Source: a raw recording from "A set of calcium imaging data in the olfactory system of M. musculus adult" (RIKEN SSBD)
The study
In vivo two-photon calcium imaging of the adult mouse olfactory system, from sensory neurons to mitral/tufted (M/T) cells, comparing activity during nasal airflow and during odors at several dilutions.

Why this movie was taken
It is one trial of a guaiacol series, not chosen for what it shows. The mouse is tracheotomized; artificial sniffing is inferred at one cycle per 0.6 s. GCaMP3 (brighter when calcium rises) is imaged in M/T cells of the olfactory bulb, inferred to be dendrites in glomeruli. Odor: guaiacol 1:1000 (inferred from the file label) for 12 s. Stimulus times were not recorded; onset near 55 s is only an estimate from signal timing in sampled trials of the series. Both panels show the same 425 x 24 µm strip, 0.66 µm per pixel. Top: fluorescence, gray, fixed contrast. Bottom: dF/F against the mean of 48-53 s, blurred: black no change, red +30%, yellow +80%, white +150% or more, blue -25%, cyan -50%. Frames are 0.101 s apart, each the mean of 3 scans, from 48.0 to 75.8 s of an 81 s recording. No motion or bleaching correction; detector offset not subtracted. No structure is labelled.

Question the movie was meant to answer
Does M/T cell calcium change around the odor exposure, where along the strip, and with what time course relative to the odor and sniff cycles?

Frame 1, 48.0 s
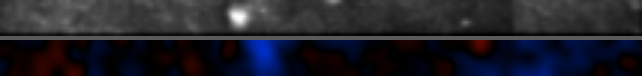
The strip crosses the olfactory bulb of a living mouse, where mitral and tufted cells carry GCaMP3, so fluorescence reports calcium inside the bulb's output neurons. Normally, sensory axons sharing one receptor type converge on a glomerulus and release glutamate onto the apical tufts of these cells; depolarization and spikes then admit calcium, while periglomerular and granule cells restrain the output by inhibition. Because the mouse is tracheotomized, air is drawn through the nose independently of its breathing, about every 0.6 s, and airflow alone can drive some glomeruli in other work. Guaiacol will test which parts of this dendritic field are excited, inhibited or indifferent.

For now the cells are in their pre-odor state. Diffuse fluorescence, probably tangled dendrites, fills the strip, and most of it stays close to its own baseline, with weak scattered fluctuations that may be mostly noise. The very bright compact body is probably a calcium-loaded or strongly expressing cell or process, but its brightness alone does not show activity. Tissue just beside it sits about 15% below its 48–53 s mean, suggesting a local process that is more active at other moments of the baseline, perhaps with airflow or spontaneous bursts, although slight tissue movement beside so bright an object could mimic this.

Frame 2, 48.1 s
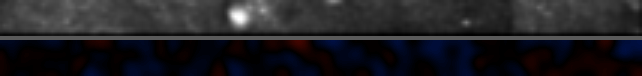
The output neurons remain at rest. The one local departure from baseline, the dip of about 15% beside the bright body, has vanished within 0.1 s, and that tissue now sits near its 48–53 s mean. Small puncta next to the body, probably dendrites or other fine processes, also stand out more clearly.

A lasting inhibition of these dendrites is therefore unlikely. A quick calcium entry, from a few spikes or an airflow-driven input, could lift GCaMP3 this fast, since the sensor brightens faster than it dims. However, a brief shift of the tissue, moving these processes into or out of the focal plane, would do the same, and one step cannot separate the two. Repetition about every 0.6 s would point to the sniff cycle, though airflow could also move the tissue at that rhythm.

Elsewhere the dendritic field shows only weak, patchy fluctuations that do not keep their places, more like noise than glomerular activity.

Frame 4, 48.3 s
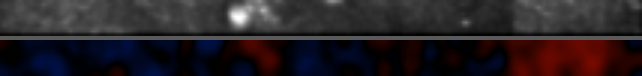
A patch of output-neuron dendrites toward one end of the strip has just taken up calcium together. About 75 µm of tissue, a plausible width for one glomerulus, rises from near baseline to roughly 8% above it within 0.1 s, and reaches about 10% by 48.3 s. The processes beside the bright body climb over the same steps, by about 5%, extending their recovery from the earlier dip, while the dendritic field between the two sites stays flat.

Mitral and tufted cells sharing a glomerulus receive common sensory input and are coupled through their tufts, so a joint, bounded rise probably reflects one such shared drive. Guaiacol is not expected until about 55 s, so airflow or spontaneous bursting is the likelier cause. The unusually straight inner edge of the patch could be a scan boundary rather than an anatomical border.

The fine structures hold their positions, which weakens sideways tissue movement as an explanation, though a focal shift remains possible. Recurrence near 48.8 s would favor sniff-locked input.

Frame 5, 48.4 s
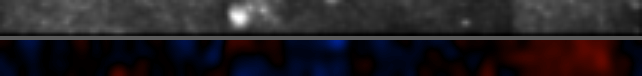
The output-neuron dendrites in the responding patch are beginning to give back their calcium: the tissue is still about 7% above baseline, down from about 10% a step earlier and slightly weaker toward its inner side. The bulk of the rise has outlasted its onset by about 0.2 s, which fits a real, shared calcium entry, though a slow focal shift could still contribute. Whether the input has already stopped cannot be told yet.

The processes beside the bright body decline as well, from about 5% above their mean back to it. Purified GCaMP3 releases calcium with a half-time near 0.13 s at body temperature (PMC4630588), so a brief input that has ended could fade this quickly. Slight movement or noise remains possible for so small a change.

A small spot farther along dips slightly, where a bright punctum lies at the edge of the imaged strip. A tiny shift across that edge could dim it, so this is weak evidence for inhibition. The remaining dendritic field stays at rest.

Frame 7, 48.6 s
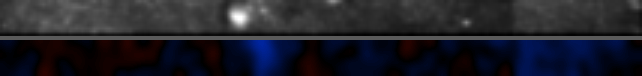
The output-neuron dendrites in the responding patch have lost their shared calcium signal and gone below their own average: about 7% above the mean at 48.4 s, near it at 48.5 s, and roughly 5% below across the patch by 48.6 s. Falling below a mean that includes active moments need not be inhibition; it could be the trough between two inputs. Losing the rise within 0.2 s is compatible with the speed of GCaMP3, so a brief calcium entry that has ended would suffice, although a focal shift could share the explanation.

The processes beside the bright body dim over the same two steps, to about 10% below their mean, and their fine puncta fade. This returns them toward their 48.0 s state after one inferred sniff interval. Airflow-linked drive or airflow-linked movement could each do this, and one repeat cannot decide. The remaining dendrites show only patchy flicker.

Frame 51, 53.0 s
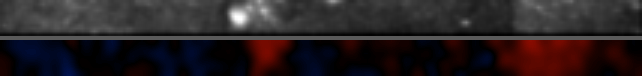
The output neurons are still in their pre-odor state, but two parts of the dendritic field now clearly follow a repeating rhythm that matches the inferred 0.6 s sniff. In the latest cycle, the end patch and the processes beside the bright body fade together from 52.4 s, reach about 5–7% below their mean at 52.7–52.8 s, then jump to roughly 10% above it by 52.9–53.0 s. The intervening dendrites show no comparable swing.

A steep rise, a slower fall and confinement to two sites fit glomeruli whose sensory axons are driven by each breath of air; in other work, airflow alone evokes responses in sensory axons of about half of glomeruli (PMC13116878). The fall is compatible with GCaMP3 kinetics, and sideways tissue movement at the sniff rhythm is only about 0.1 µm. Airflow-locked focal shifts could still contribute. This rhythm is the baseline against which guaiacol must be judged.

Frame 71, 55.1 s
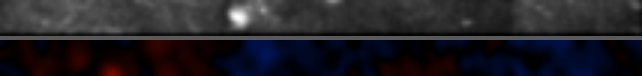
The output neurons still follow airflow, with no distinct guaiacol response by 55.1 s. The end patch and the processes beside the bright body dip to about 11–13% below their means at 54.5–54.6 s. The processes then climb to about 8% above by 54.7–54.8 s, and are falling again by 55.1 s. This trough comes about 1.8 s after the one at 52.7–52.8 s, as three 0.6 s sniffs would predict.

The two sites do not rise equally. The end patch only regains its mean, well short of its level at 53.0 s, so its drive may have weakened, through receptor adaptation or inhibition, or this may be ordinary variation between breaths.

The dendrites on the other side of the bright body brighten by only about 2% at 54.5 and 55.1 s, when the two sites are low. Their cells may prefer an opposite sniff phase, but tissue tilting through focus could also produce such a seesaw. One repeat is too little to call this odor onset.

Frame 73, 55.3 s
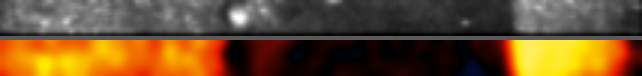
Guaiacol has probably reached the nose: the output neurons at two separate sites take up calcium together, far beyond their airflow rhythm. Between 55.1 and 55.3 s, the end patch climbs from slightly below its mean to about 45% and then 90-100% above it. The dendrites on the other side of the bright body, about 150 µm of tissue, reach roughly 20–30% and then 50-70%. Sensory axons carrying guaiacol-sensitive receptors are probably releasing glutamate onto the tufts there, perhaps in two or more glomeruli. The onset matches the 55 s estimate, but that estimate itself came from signal timing.

The dendrites between the sites stay flat, and puncta brighten in place, so a focal shift cannot easily explain this. The joint rise also argues against the tilting seesaw I suggested.

The processes beside the bright body merely go from about 7% below their mean to slightly under 10% above it, on their usual sniff schedule. Sensitivity to airflow therefore does not predict this odor response: the end patch has both, these processes so far only the rhythm.

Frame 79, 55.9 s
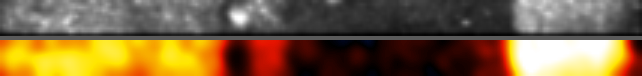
Guaiacol now drives the output neurons with three different time courses. In the end patch, calcium keeps building from about 90–100% above baseline to a peak near 150–155% at 55.6–55.7 s, averaged over its inner part, and has only begun to ease by 55.9 s, with no trough between sniffs. Strong input probably arrives faster than GCaMP3 can dim.

The dendrites on the other side of the bright body instead peak near 55.4 s, fall to roughly 30–40% by 55.7–55.8 s, then jump to about 75% at 55.9 s. That second surge comes about one sniff after the first, as expected if each inhalation delivers a fresh pulse of odor, with weaker drive or stronger inhibition between pulses.

The processes beside the bright body climb to about 35% at 55.5–55.6 s, and their next trough stays about 15% above baseline. They probably respond to guaiacol after all, later and more weakly, so my "only the rhythm" was premature. The dendrites between remain nearly flat.

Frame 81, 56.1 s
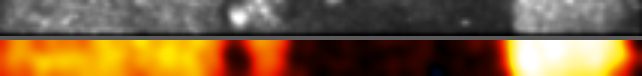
The output neurons are now passing through a second guaiacol-driven sniff, and the sites do not peak together. The dendrites on the far side of the bright body hold roughly 75–80% above baseline through 56.0 s and slip to about 65% at 56.1 s. Meanwhile, the processes beside the body are still climbing, from about 25% to 40% and then 45%.

Both sites surged in this same order one sniff earlier, which supports a real lag of about 0.1–0.2 s, coarsely sampled at 0.1 s. Their sensory input probably reaches threshold at different moments after inhalation, through differences in receptor affinity, odor arrival or inhibition. The processes already exceed their previous peak, so their drive or residual calcium is building across sniffs.

The end patch has passed its maximum and eases to about 140% by 56.1 s. The bright body itself changes by only about 10%, some of it probably spilling over from its neighbors, which makes a focal shift less likely, and its brightness probably does not reflect guaiacol-driven activity. The dendrites between stay nearly flat.

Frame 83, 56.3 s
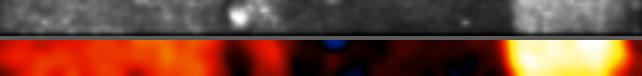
The output neurons are between guaiacol pulses, and two sites give up calcium together. From 56.1 to 56.3 s, the dendrites on the far side of the bright body fall from about 65% above baseline to about 35%, and the processes beside it from about 45% to 25%. The far-side level matches the trough near 55.7-55.8 s, one sniff earlier, so sensory drive probably lapses after each inhalation, perhaps helped by inhibition. The processes are also heading back toward their earlier low, so my suggestion that their residual calcium builds across sniffs looks weaker.

Near-halving within 0.2 s is what GCaMP3 can follow once calcium entry stops: the purified sensor releases calcium with a half-time near 0.13 s at body temperature (PMC4630588). Movement is not needed to explain these falls.

The end patch slips only modestly, to about 130% in its inner part. Its input probably outlasts the inhalation, or its calcium clears more slowly. The dendrites between stay near baseline, with only weak, scattered dips.

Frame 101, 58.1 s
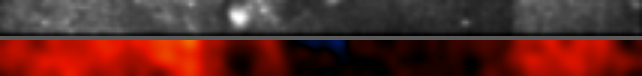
Guaiacol is probably still reaching the nose, but the end-patch output neurons have lost most of their response while the other two sites keep firing with each sniff. Three sniffs on, at the same phase, end-patch calcium is roughly 25% above baseline instead of about 130%. It falls from about 70% at 57.5 s, even as the dendrites on the far side of the bright body surge to about 65% by 57.7–57.8 s, not far below their earlier peaks.

A lapse in odor delivery therefore cannot easily explain the loss. The end patch was the most strongly driven site, so its sensory neurons may have adapted, or periglomerular inhibition may be suppressing transmitter release there. In other work, raising odor concentration turns steady inhalation-locked glutamate release into strongly adapting release in many glomeruli (PMC8059884). The signal halves within about 0.3 s, so my suggestion of slow calcium clearance looks wrong.

The processes beside the body again lag, peaking near 35% at 57.8–57.9 s and returning to about 13%, so their calcium is not accumulating across sniffs. The dendrites between remain near baseline.

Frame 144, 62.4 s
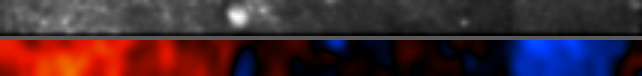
The end-patch output neurons have gone from excited to suppressed. Their calcium, about 25% above baseline at 58.1 s, crossed its mean near 58.9 s and now sits roughly 15-20% below it across most of the patch. It stays there for a whole sniff, deeper than the pre-odor troughs and almost without the airflow rhythm. Receptor adaptation could remove both odor and airflow drive. Inhibition from periglomerular or granule cells could also hold these cells silent, and calcium alone cannot separate the two. In other work, suppressed mitral/tufted calcium was nearly always matched by reduced glutamate input in the same glomerulus (PMC8059884), which favors a loss of sensory drive. The sharp confinement argues against bleaching or a general focal drift.

The dendrites on the far side of the bright body still follow each sniff, surging to about 45-50% at 61.9 s, sinking to about 12% by 62.3 s and rising again. Odor is therefore probably still arriving. Their strongest activity now lies farther from the body, while the nearer part has weakened to about 30-35%, perhaps a second glomerulus adapting separately.

The processes beside the body still peak later, at 62.0 s, but reach only about 20%.

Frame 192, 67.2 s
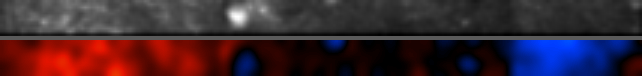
The bulb's output neurons stay split late in the odor period: one site still responds, one stays suppressed and one is back near its resting rhythm. The dendrites on the far side of the bright body surge to about 45% above baseline at 66.7 s, sink to about 8% by 67.1 s and start rising again at 67.2 s. Guaiacol is therefore probably still arriving, with little further adaptation of this input since 61.9 s. Their nearer part joins the surge at about 33%, much as it did at 61.9 s, so it has stayed the weaker part without declining further.

The end patch remains about 15-20% below baseline through the whole sniff, nearly 5 s on. Such a stable, almost unmodulated level suits either persistent inhibition or adapted sensory axons that no longer respond even to airflow.

The processes beside the body now swing only from about 8% above baseline to 7% below, roughly their pre-odor range, so their guaiacol response has mostly faded. A 12 s pulse starting near 55.2 s would end about now; the next sniffs should show whether the end patch recovers.

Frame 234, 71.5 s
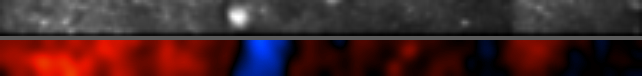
Guaiacol delivery has probably ended, and the bulb's output neurons are trading states. The far-side dendrites, which pulsed to about 45% at 66.7 s, reach only 34% at 67.3 s and about 23% by 67.9 s, some 12–13 s after their first response. A 12 s exposure would predict this, and three repeat trials show the drop at the same delay. Yet the pulses persist and regain about 30% by 71.0 s, so odor probably lingers in the nose or tubing while adapted or inhibited cells recover.

The end patch, flat at 15-20% below baseline at 67.2 s, again swings with each sniff, from about 10-12% below at 71.3-71.4 s to about 11% above in its inner part at 71.5 s. The swing is already as large as before odor, but its peaks come about 0.15 s earlier in the sniff cycle than the airflow peaks did, close to the far-side odor pulses. Renewed odor drive therefore fits better than a simple return of the airflow rhythm.

The processes beside the body sank from about 68 s and now sit about 17-20% below baseline for the whole sniff. Their silence follows the presumed odor end, perhaps through inhibition or spent sensory drive. Opposite changes at the two sites argue against uniform bleaching or drift, though a local focal shift remains possible.

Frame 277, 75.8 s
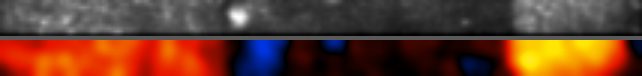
The end-patch output neurons have not settled back to rest; they respond strongly again. Their calcium falls from about 60-70% above baseline at 75.2 s to 20-25% at 75.5 s, then returns to 65-75% by 75.7-75.8 s. That far exceeds the pre-odor airflow swing and has grown sniff by sniff since 71.5 s, with peaks that keep the earlier, odor-like phase.

If delivery ended near 67 s, residual guaiacol at falling concentration could explain this. Strongly driven sensory neurons may adapt and fire again as concentration drops. Silencing by sustained depolarization is another possibility, although normal mouse sensory neurons resist it better than those lacking olfactory marker protein (PMC7198493). This patch responded most strongly at onset, then fell silent, which would suit high-affinity receptors. Release from inhibition, perhaps with rebound firing, remains possible.

The far-side dendrites still cycle between about 10% and 37%, consistent with lingering odor, and their pulses have strengthened slightly since 71.5 s. They follow the end patch by only about 0.03 s on average. The processes beside the body stay about 15-20% below baseline, so recovery is not general; ongoing inhibition may hold them down.

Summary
Sensory axons sharing a receptor converge on glomeruli and excite mitral/tufted dendrites, while local inhibition restrains them. From 48 to 55 s, an end patch and the processes beside the bright body followed a 0.6 s rhythm weakly, swinging by about 7–9%; local focal movement could partly mimic it, but sideways movement at that rhythm was only about 0.1 µm. Between 55.1 and 55.3 s, calcium surged in the end patch and the far-side dendrites; the processes joined later and more weakly. Dendrites between them stayed near baseline.

The sites then diverged. The end patch peaked near 155% at 55.65 s, fell to about 25% by 58.1 s, crossed its baseline near 58.9 s and lay 15–20% below it, almost without rhythm, through 67.2 s. It regained a rhythm by 71.5 s and reached 65–75% by 75.8 s. The processes faded during the odor and sank to 15–20% below baseline from about 68 s. Far-side dendrites pulsed with every sniff, at about 75% early and 45% by 66.7 s; their pulses halved to about 22% by 67.9 s, then recovered to about 37%.

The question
The movie answers this in large part. Calcium clearly changes around the expected exposure: 48.0 and 48.6 s show rest, and 55.9 s shows strong responses in the end patch and far-side dendrites, a smaller one beside the body and little between. The kymograph shows abrupt far-side onset and repeated sniff-rate pulses; 58.1 s shows the end patch fading, and 75.8 s shows it active while the processes are suppressed. Three repeat trials show the same sequence of excitation, decline and late return at the end patch, though suppression there was weaker in one, so the pattern is not a chance event of one trial.

Timing relative to guaiacol is inferred, because no stimulus or airflow trace exists. The far-side pulses drop 12–13 s after onset in every trial, even where onset came 0.4 s later, which fits a 12 s exposure. Without an air-only trial, causation is inferred. Glomerular identity is also unconfirmed.

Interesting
1. The end patch passes from strongest excitation to suppression and back. High-affinity sensory neurons may adapt and then recover; in other work, suppressed mitral/tufted calcium usually accompanies reduced glutamate input (PMC8059884), which favors this, but inhibition is an alternative. The sequence is convincing, its mechanism uncertain. Imaging sensory-axon calcium across dilutions, with and without local GABA-receptor blockers, could separate these.

2. The end patch's late pulses peak about 0.15 s earlier in the sniff cycle than its pre-odor airflow pulses, and nearly together with the far-side odor pulses. The late rhythm is therefore probably odor-driven and not simply restored airflow drive. Far-side pulses also recover after 70 s, which a plain fall in odor would not predict; recovery from adaptation or from inhibition could do it. The timing is fairly certain and repeats, the cause is not. A photoionization detector, recorded airflow and varied pulse lengths would test it.

3. Processes beside the bright body lag the far-side dendrites, by one or two frames in the first sniffs, about 0.06–0.08 s on average over 56–58 s and only 0.02–0.03 s by 60–67 s. They become suppressed only after the presumed odor end. Receptor affinity or inhibition may set both phase and duration. The early lag recurs in the repeats but is below the frame interval. Faster imaging with a structural reference channel and shifted sniff rates would test it and exclude focal movement.

